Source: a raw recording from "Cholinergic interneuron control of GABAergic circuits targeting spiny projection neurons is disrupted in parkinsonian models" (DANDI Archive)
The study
Cholinergic interneurons release acetylcholine, which acts on GABAergic interneurons that regulate spiny projection neurons. The authors examine this circuit in brain slices from control and Parkinson's-model mice.

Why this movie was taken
It is one of many repeated trials imaging electrically evoked acetylcholine release for comparison between groups; it was not chosen for what it shows. This is a control male C57BL/6 mouse (mouse 2, slice 3, field 1, trial 1), in a live 280 µm sagittal slice. Two-photon imaging at 920 nm of striatum expressing GRAB-ACh3.0, a membrane sensor that brightens on binding extracellular acetylcholine. Left: fluorescence, fixed contrast. Right: dF/F against the 3 s before the pulse, black -20% to white +150%. Field is a disc 50 µm across; displayed pixels 0.13 µm; black corners and central dot are unscanned. 168 frames, about 0.05 s apart, 0 to 8.58 s. A single electrical pulse is logged at 4.95 s, from a bipolar electrode outside the field. Frames are smoothed in time (1-2-1 over 3 frames) and space, blurring onsets slightly; fine flicker is photon noise. Motion and bleaching are uncorrected. Any drug present in this trial is not stated here.

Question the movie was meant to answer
Does the acetylcholine signal change around a single electrical pulse in control striatum, and if so when, where and for how long?

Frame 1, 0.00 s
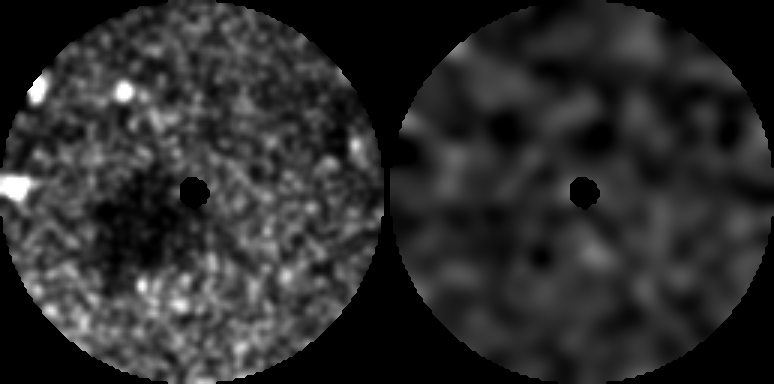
Striatal neuropil at rest fills this field: a dense mesh of dendrites, axons and glial processes whose membranes carry GRAB-ACh3.0, an M3 receptor-based sensor facing the extracellular space. The sensor lights the mesh diffusely and leaves a dim gap roughly 10-15 µm across, probably the soma of a spiny projection neuron, since a membrane sensor leaves the cell interior dark; a vessel or unlabelled cell is possible. The few intense puncta may be sensor aggregates or autofluorescent granules.

Cholinergic interneurons are only a small fraction of striatal neurons, but their axons branch so densely that release sites are estimated to lie only 1-2 µm apart [PMC8878708]. They fire spontaneously in slices, acetylcholinesterase clears the transmitter quickly, and released acetylcholine excites GABAergic interneurons through nicotinic receptors, while muscarinic autoreceptors restrain further release. A single pulse at 4.95 s should recruit many of these axons together, testing how much acetylcholine escapes and how long it lasts.

For now the tissue shows no release event, only local mottling at the level of photon noise. The whole neuropil, however, averages about 8% above the level chosen as reference, the 3 s before the pulse. Fresh, not yet bleached sensor is the likeliest reason; a higher tonic acetylcholine level would look the same and cannot be excluded.

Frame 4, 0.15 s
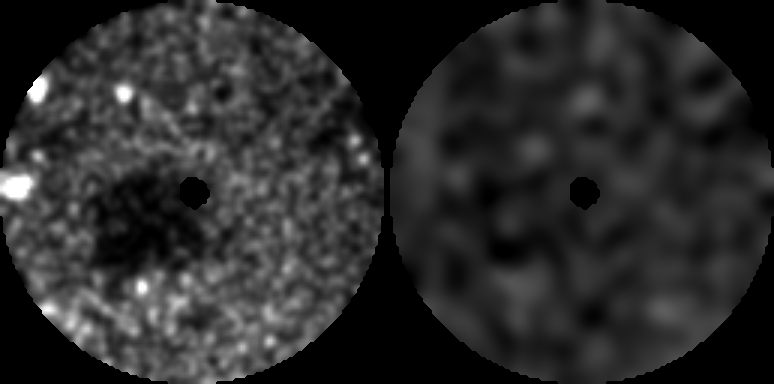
The striatum stays at rest, with no acetylcholine release event that the sensor can resolve. The faint dF/F patches shift or fade from one frame to the next and never join into a spreading rise, so they fit photon noise better than transmitter escaping from particular axon sites. The neuropil as a whole stays 7-9% above the pre-pulse reference, a steady offset rather than a transient, probably sensor that has not yet bleached.

This does not mean the cholinergic axons are silent. In other slice work these interneurons pace at roughly 3-10 spikes per second [PMC8878708], so over 0.15 s many would fire once or not at all, and out of step with one another. Acetylcholine from such scattered release is probably cut down by acetylcholinesterase before it binds enough sensor to stand out here.

The dim gap keeps its place and outline within the labelled neuropil, as expected of a cell body or vessel rather than a local dip in acetylcholine. The intense puncta also persist in place, consistent with aggregates or autofluorescent granules.

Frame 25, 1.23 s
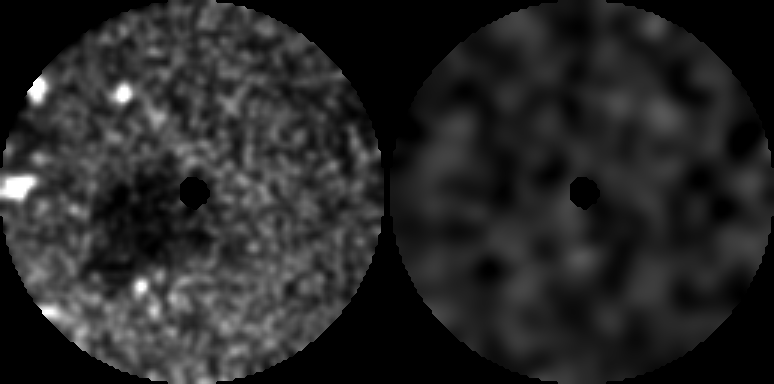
The striatum shows no resolvable acetylcholine release over this second, but its sensor fluorescence sinks slowly. A brief dF/F patch beside the scan centre at 0.87 s is no stronger than the flicker elsewhere and is gone by 1.03 s, so it is not good evidence of a release site.

The longer wait does add something. If the cholinergic interneurons pace here as in other slices, most axons in the field should have fired at least once by now, yet no shared rise appears. Their spikes are therefore probably too unsynchronised, and acetylcholinesterase too effective, for a field-wide transient; small local releases could still be hidden in the noise.

The neuropil average falls from about 8% above the pre-pulse reference to about 2%, unevenly, with ripples of a few percent. Because it falls over a second and in bright and moderately bright neuropil alike, bleaching of a light-sensitive part of the sensor is the likeliest cause. A decline in tonic acetylcholine could add to it, and this movie cannot separate the two. The dim gap, probably a soma, holds its place.

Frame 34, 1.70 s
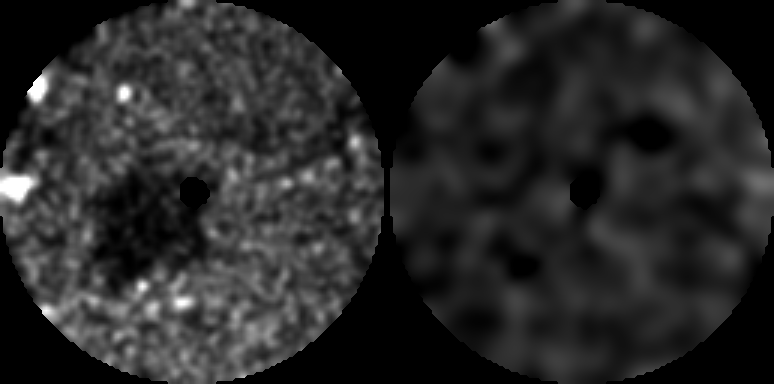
The striatum remains at rest, with no resolvable acetylcholine release. The strongest brief dF/F patch, in the neuropil beyond the scan centre at 1.34 s, has faded by 1.44 s and does not spread, so it cannot be told from photon noise.

A small area in the same half of the neuropil reads below baseline from about 1.54 s and is broader by 1.70 s. A local fall in tonic acetylcholine is conceivable, but such a sharply bounded dip a few microns wide is hard to reconcile with diffusing transmitter. More likely it is noise or slight tissue movement, which brings less labelled membrane into the focal plane.

Around 1.34-1.44 s, one intense punctum appears to join a thin, faint streak running toward the probable soma. That punctum may therefore sit on a labelled neurite, perhaps as a swelling or sensor-rich spot, rather than being a free autofluorescent granule.

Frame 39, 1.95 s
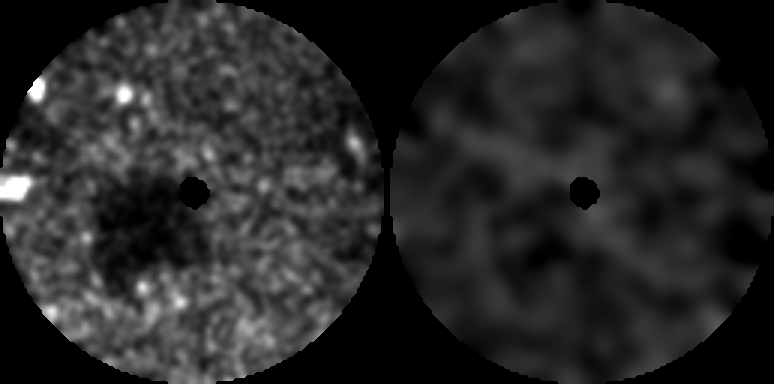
The striatum is still at rest, with no acetylcholine release that the sensor can resolve. The below-baseline patch in the neuropil weakens at 1.75 s and is gone by 1.80 s, which supports noise or slight movement over a local fall in tonic acetylcholine. A patch of raised dF/F at the field edge also fades within about 0.1 s, and another dip appears at that edge by 1.95 s.

The speed of these changes is informative. In other brain slices GRAB-ACh3.0 was reported to respond in about 0.1 s and to recover over 0.9-3.7 s [PMC9363114], so a true release should outlast its onset by several frames even where acetylcholinesterase clears the transmitter quickly. Patches that vanish in two or three frames are too brief for that.

One intense punctum bordering the probable soma dims after 1.75 s while the neuropil around it does not, perhaps because a thin process shifts slightly out of focus.

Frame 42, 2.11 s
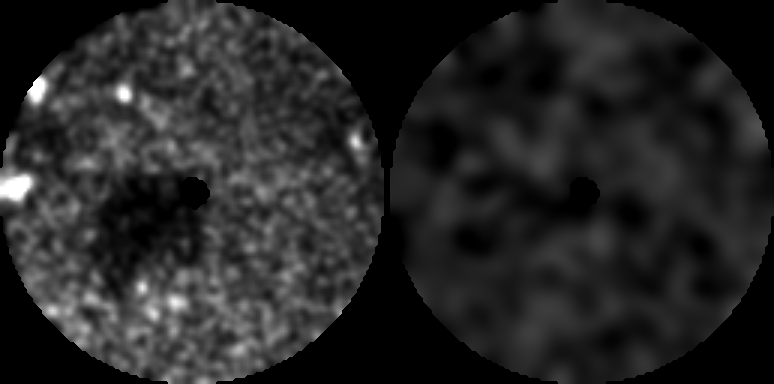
The striatum stays at rest, with no resolvable acetylcholine release. The below-baseline patch at the field edge weakens at 2.00 s and is gone by 2.06 s, while a small raised patch in the neuropil on the same side fades just as fast. Equal, short-lived swings in both directions fit photon noise. Release from cholinergic axons should instead give a rise that outlasts its onset, given the sensor's slow unbinding.

The puncta bordering the probable soma also vary in brightness from frame to frame, and one is bright again at 2.00 s. The dimming noted at 1.95 s may therefore be noise too and need not mean that a process left focus. The soma's outline and the brightest puncta hold their positions, so the tissue has not moved noticeably.

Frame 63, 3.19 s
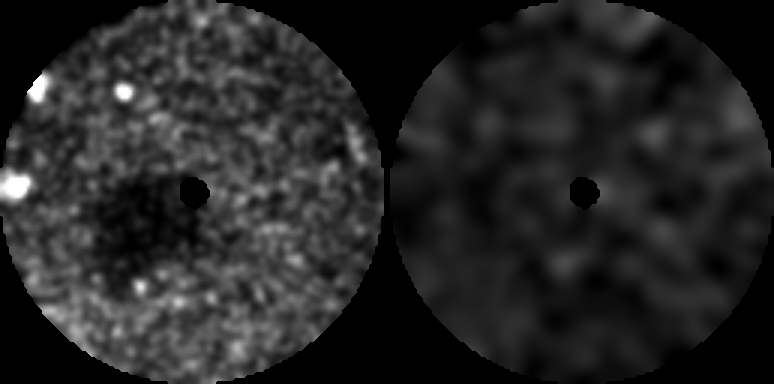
The striatum remains at rest, with no resolvable acetylcholine release for another second. Raised patches, such as those near the field edge at 2.98 s and in the neuropil at 3.19 s, are small and scattered, and none builds up across successive views as sensor held by acetylcholine should.

These moments now fall inside the 3 s reference period, so a near-zero average is partly built in. The more useful evidence is the shape of the trace: the neuropil drifts down by only about 1-2% over the interval, the shallow tail of the earlier decline, and carries no step or hump. That argues against a synchronised burst or pause of the cholinergic interneurons large enough to shift the sensor. Unsynchronised pacemaking with fast clearance by acetylcholinesterase remains the likely state, though spiking itself is not visible here.

The faint streak beside one intense punctum reappears at 2.98 s, running toward the probable soma as before. Its return in the same place modestly strengthens the idea of a labelled neurite there.

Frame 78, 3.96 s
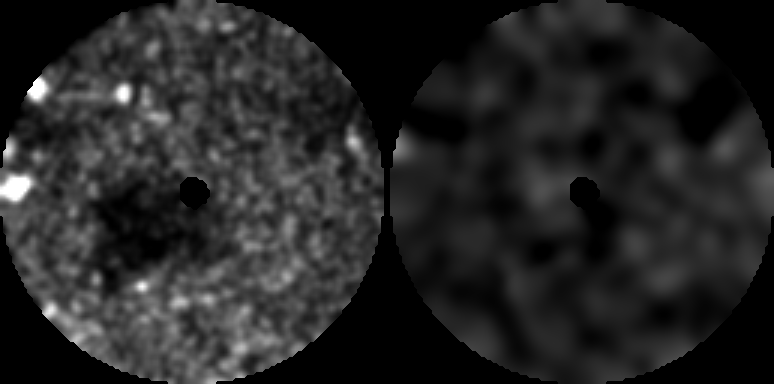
The striatum is still at rest about 1 s before the pulse, with no resolvable acetylcholine release. Raised patches at 3.29 and 3.44 s in the neuropil beyond the scan centre are gone by 3.60 s, too brief for sensor that unbinds slowly.

At 3.96 s several dips sit beside small rises: at both sides of the field edge and around the scan centre, where the probable soma's border looks slightly altered. Local loss of tonic acetylcholine would not naturally pair with a neighbouring gain, so a slight shift of tissue or focus, moving labelled membrane in and out of the plane, is a plausible cause; noise remains possible.

A thin streak now links one intense punctum to another at the field edge, away from the soma. With the faint streak seen earlier on the soma side, this suggests a process passing through the punctum, possibly a varicose axon or spiny dendrite; its cell type cannot be told.

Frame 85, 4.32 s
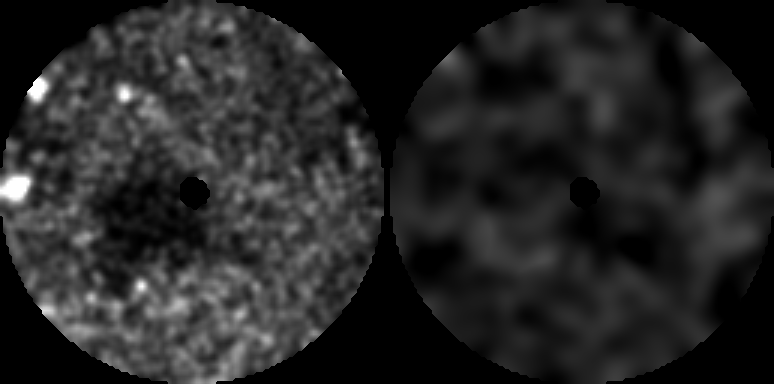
The striatum is still at rest about 0.6 s before the pulse, with no resolvable acetylcholine release. The paired dips and rises of 3.96 s mostly dissolve within 0.1-0.25 s: the dip beside the probable soma is largely gone by 4.01 s, and the one at the far field edge shrinks and is gone by 4.21 s. With the soma and bright puncta still in place, noise or a very small, reversible focus shift explains these better than lasting tissue movement or a fall in tonic acetylcholine. New faint patches at 4.32 s are no stronger than the earlier flicker.

The streak linking two puncta at 3.96 s has gone by 4.06 s, so my suggestion that a process runs through the inner punctum was too strong on that side. The faint streak toward the soma returns at 4.06-4.11 s and again at 4.32 s, so a labelled neurite remains plausible there.

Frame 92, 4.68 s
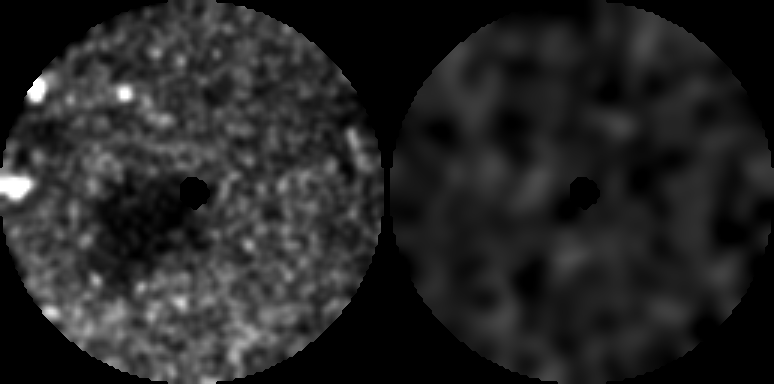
The striatum is still at rest about 0.27 s before the pulse, with no resolvable acetylcholine release. Raised dF/F patches in the neuropil stay weak and never join, so this last stretch gives a usable baseline for judging the response.

The one shared change is a small one downward: the neuropil average sits 2-3% below reference from 4.37 to 4.57 s and is back by 4.68 s. A brief lull in tonic acetylcholine is conceivable. Dips of similar size shortly before the pulse occur in other recordings of this study, however, so a small fluctuation of the illumination or a disturbance common to the trials is likelier.

A deeper local dip lies in the neuropil bordering the probable soma, clearest around 4.37-4.42 s and gone by 4.62 s. At its clearest, the dark soma seems to extend a short tapering arm into that spot. The area of the dark gap does not measurably grow, so noise in dim neuropil is the simplest reading, although a dendrite base drifting briefly into focus is possible.

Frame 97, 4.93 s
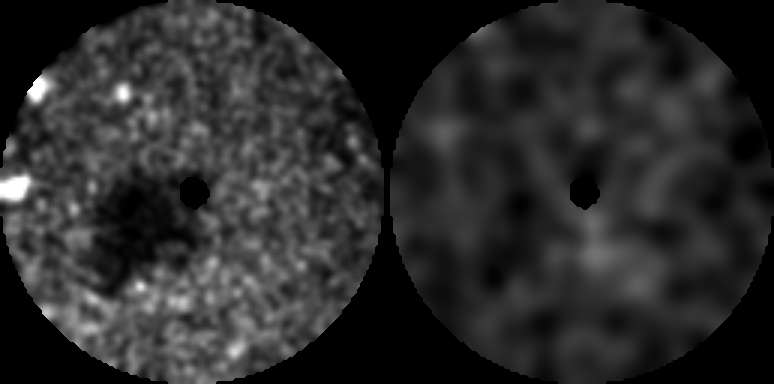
The striatum begins to release acetylcholine as the pulse arrives. Until 4.88 s the neuropil average stays within about 1% of baseline; at 4.93 s it reaches 7-8%, several times the usual frame-to-frame wander, and more than a third of the neuropil now exceeds 10% dF/F against 11-16% just before. This frame is still being scanned when the pulse falls at 4.95 s, and smoothing mixes in part of the next, so the lift fits acetylcholine starting to bind within tens of milliseconds of the shock.

Such a broad onset is what one expects when an electrical pulse fires many cholinergic axons together, either directly or through other excited fibres, instead of waiting for their unsynchronised pacemaking.

The lift looks stronger around the scan centre than at the rim. That order should not be read as acetylcholine spreading outward, because other fields in this study show the same lag of the rim, which points to the order of scanning. A patch bordering the probable soma is the brightest spot, but neuropil there is dim and noisy, so a preferred release site is not established. The soma and brightest puncta stay in place, arguging against a large tissue shift.

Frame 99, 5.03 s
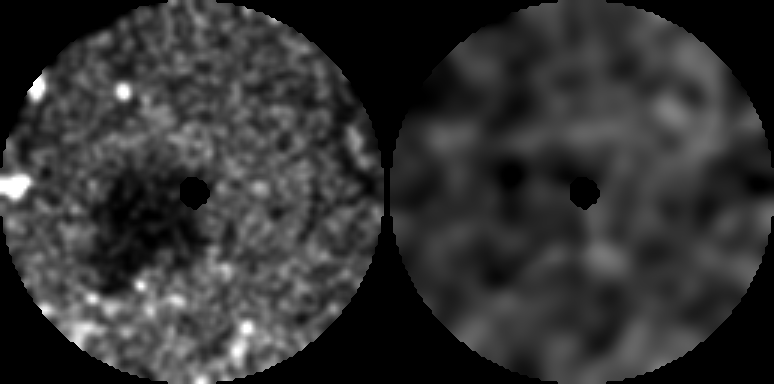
The striatum now gives a clear acetylcholine response to the single pulse. The neuropil average climbs to 15% at 4.98 s and about 16% at 5.03 s, roughly twelve times the baseline scatter, and smoothing blunts the true peak. The sensor therefore peaks within about 0.1 s of the shock, in line with the 90-105 ms onset reported for it in slices [PMC9363114].

The rise covers nearly the whole neuropil. About two thirds of it exceeds 10% dF/F, and most sectors gain 11-23%; the weakest outer neuropil, at the field edge beyond the probable soma, gains 7-8%. Closely packed axons of many cholinergic interneurons firing together explain this better than one varicosity, though diffusion between neighbouring sites could also smooth the pattern.

The dark soma interior gains only about a tenth of the absolute fluorescence gained by the neuropil. That is expected of a membrane sensor outside the cell, and it argues against a flash of stray light from the stimulus. The brightest spots, one bordering the soma and one in the neuropil beyond the scan centre, barely exceed what noise can produce, so individual release sites are not resolved.

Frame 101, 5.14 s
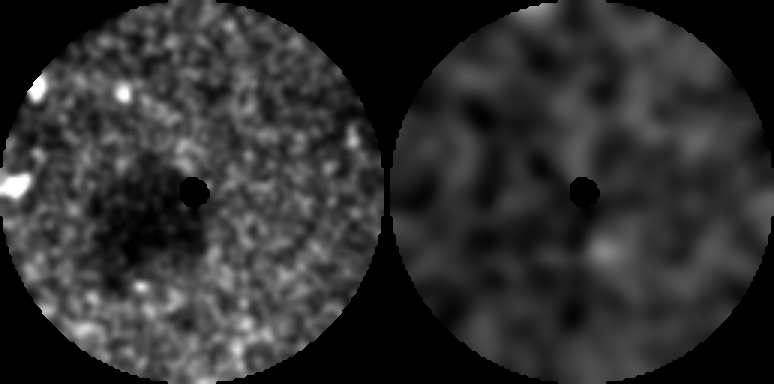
The striatum is past its acetylcholine peak. The neuropil average eases from about 16% to 14% at 5.09 s and 13% at 5.14 s, still ten times the baseline scatter, and more than half of the neuropil remains above 10% dF/F. About 0.2 s after one brief pulse the balance has tipped from release to loss. The release itself was probably over within milliseconds; what persists is sensor still occupied while acetylcholine is hydrolysed by acetylcholinesterase and diffuses away.

The signal looks patchier as it falls because photon noise is now a larger share of it. The patch away from the soma fades along with the rest of the neuropil, and the patch between the scan centre and the probable soma's border also stays up while the field is up. Their timing fits the shared response, although a genuine local hotspot cannot be told from noise in a single trial.

A response of this kind would be expected to reach nicotinic receptors on nearby GABAergic interneurons, which inhibit spiny projection neurons, but nothing in this field reports that step.

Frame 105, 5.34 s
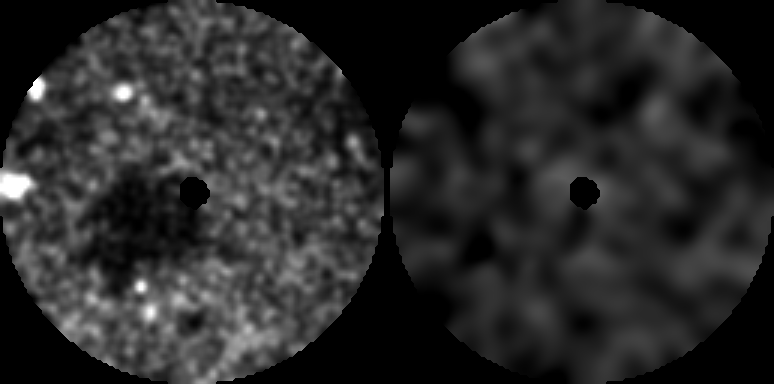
The striatum clears its acetylcholine signal steadily. The neuropil average falls to 10% at 5.19 s, 7% at 5.24 s and about 4-5% at 5.34 s, so half the peak is lost within about 0.2 s of it. The decline follows a roughly exponential course with a time constant near 0.25 s, and it runs across the whole neuropil with no front moving through it.

This sets an upper limit on how long the transmitter lingers, because the sensor must also let go of it. Rapid hydrolysis by acetylcholinesterase is the probable main reason: in other striatal slices, inhibiting that enzyme prolongs GRAB-ACh3.0 transients after a single pulse without clearly enlarging their peak [PMC13449880]. Diffusion out of the neuropil would contribute as well.

The raised patch beside the probable soma weakens with the rest of the field. Small dips near the soma's border and at the field edge come and go within a few frames in dim neuropil, as they did before the pulse, and the outline of the dark gap does not measurably change.

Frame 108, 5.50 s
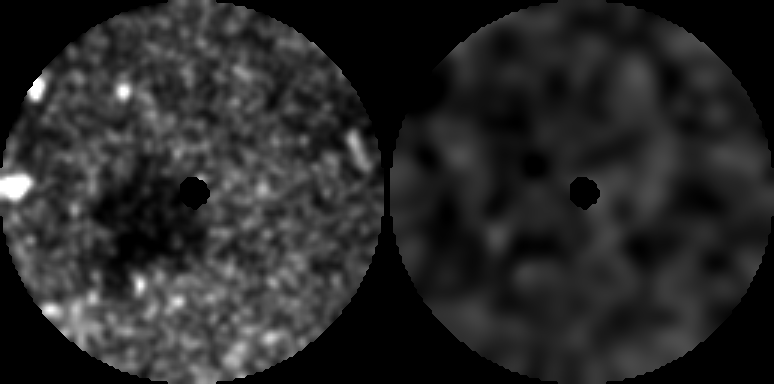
The striatum has nearly finished clearing the evoked acetylcholine. At 5.39-5.50 s, 0.44-0.55 s after the pulse, the neuropil average is down to 2-3%, about twice the baseline scatter and less than a fifth of the peak. No second rise appears, so neither a rebound volley of the cholinergic axons nor a late wave of acetylcholine diffusing in from outside the field is evident.

The shape of the whole event, a fast rise with a single smooth decay, fits one synchronous release followed by clearance. Muscarinic autoreceptors may help to prevent further release in this window, but a single pulse does not test them.

The residual patch between the scan centre and the probable soma's border shrinks with the rest of the neuropil and is gone by 5.50 s. Brief gains and losses along the soma's border are of the size seen before the pulse. The rod-like structure at the field edge lies in its earlier place, supporting a real labelled process.

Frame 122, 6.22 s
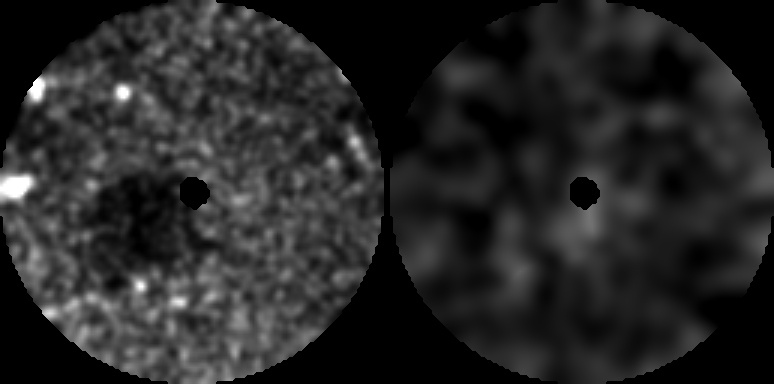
The striatum is back at its acetylcholine baseline. From about 5.55 s, 0.6 s after the pulse, the neuropil average stays within 2% of reference, with neither a delayed rise nor a lasting fall. In other work, excitation of cholinergic interneurons can be followed by a pause in their firing of a few hundred milliseconds [PMC8878708]. No undershoot beyond baseline scatter follows the response here. Either the axons were driven without such a pause, or tonic acetylcholine is too low, or the sensor too slow, to report one.

The most distinct rises hug the probable soma's border near the scan centre: a small one at 5.86 s fades by 5.96 s, and a broader one appears at 6.17-6.22 s on another part of that border. They stay confined to the edge of the dark gap while the rest of the neuropil is flat. Noise is the likeliest source, since dF/F exaggerates flicker where baseline fluorescence is low; a slight focus shift is also possible.

The faint streak from one punctum toward the soma's side of the field returns at 5.75-5.86 s, again supporting a labelled neurite.

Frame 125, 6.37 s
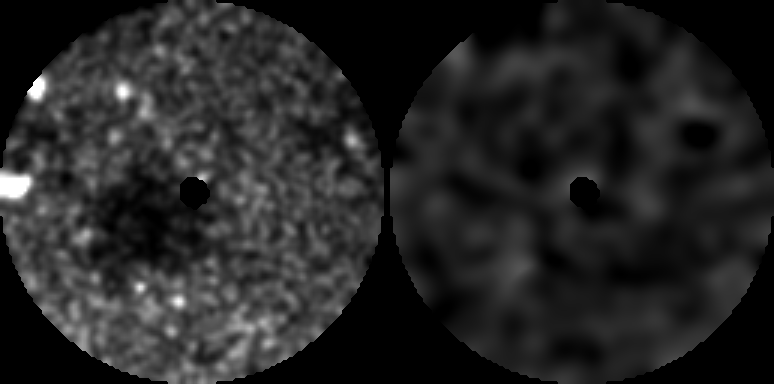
The striatum stays near its acetylcholine baseline 1.27-1.42 s after the pulse, with no late release. The rise along the probable soma's border near the scan centre weakens by 6.32 s and is gone by 6.37 s. It never spread into the surrounding neuropil, which the evoked release filled almost at once, so it is better explained by noise in dim neuropil or a slight focus shift than by acetylcholine. The size of the dark gap stays within its usual flicker.

A sharper dip forms in the neuropil near the opposite field edge from 6.32 s, while the rod-like process beside it shrinks to a single spot. A labelled process leaving the plane could explain both. A pause in cholinergic firing would be expected to lower tonic acetylcholine over a wider area than these few microns.

A short bright segment next to one punctum, on its soma side, is again visible at 6.37 s, consistent with the suspected neurite.

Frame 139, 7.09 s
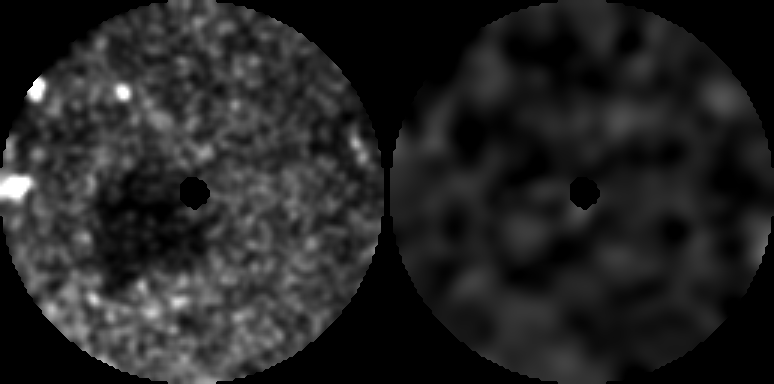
The striatum stays near its acetylcholine baseline 1.4-2.1 s after the pulse, with no late release and no lasting fall. A broad, faint lift in the neuropil beyond the scan centre at 6.47 s has broken up by 6.63 s, and a similar one at 6.99 s is patchy again by 7.09 s. Neither moves the neuropil average above baseline, so noise is likelier than cholinergic axons firing together.

The dip near the field edge broadens at 6.47 s and has largely gone by 6.63 s, while the rod-like process beside it reappears. That fits a process briefly leaving focus better than a pause in cholinergic firing.

The probable soma shows a blunt dark corner away from the scan centre, toward the field edge. It belongs to the cell's standing outline, perhaps a dendrite base, since the gap keeps the same shape and area as in earlier views when several frames are taken together. The streak from the inner punctum recurs at 6.63 and 6.83 s, and a faint spot lies along its course at 7.09 s, further supporting a neurite.

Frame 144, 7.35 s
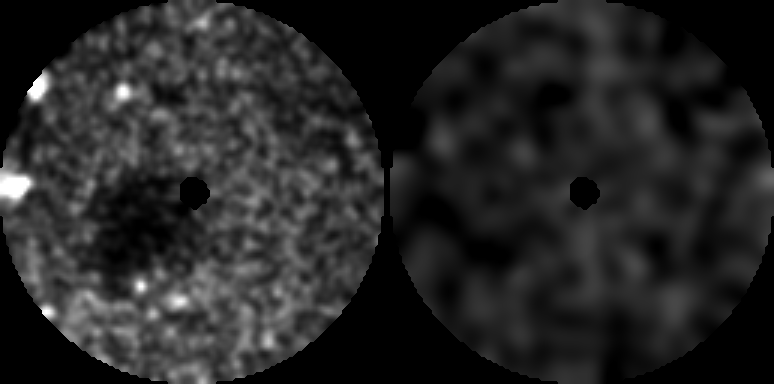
The striatum stays near its acetylcholine baseline 2.1-2.4 s after the pulse, with no late release and no lasting fall. The clearest rise, a patch a few microns wide in the neuropil near the field edge, peaks at 7.14 s and is gone by 7.19 s, much too fast for slowly unbinding sensor. A faint lift around the scan centre at 7.24-7.30 s is patchy again by 7.35 s, so noise remains the likelier source.

The inner punctum's streak is now a thin line several microns long, clearest at 7.19 s and lost by 7.30 s. Its continuity over several successive views is the best support yet for a labelled neurite. The rod-like process fades over the same interval, while a punctum on the probable soma's border sharpens from 7.19 s and stays bright, without a spreading rise around it. A small focus shift could explain all three better than local acetylcholine binding.

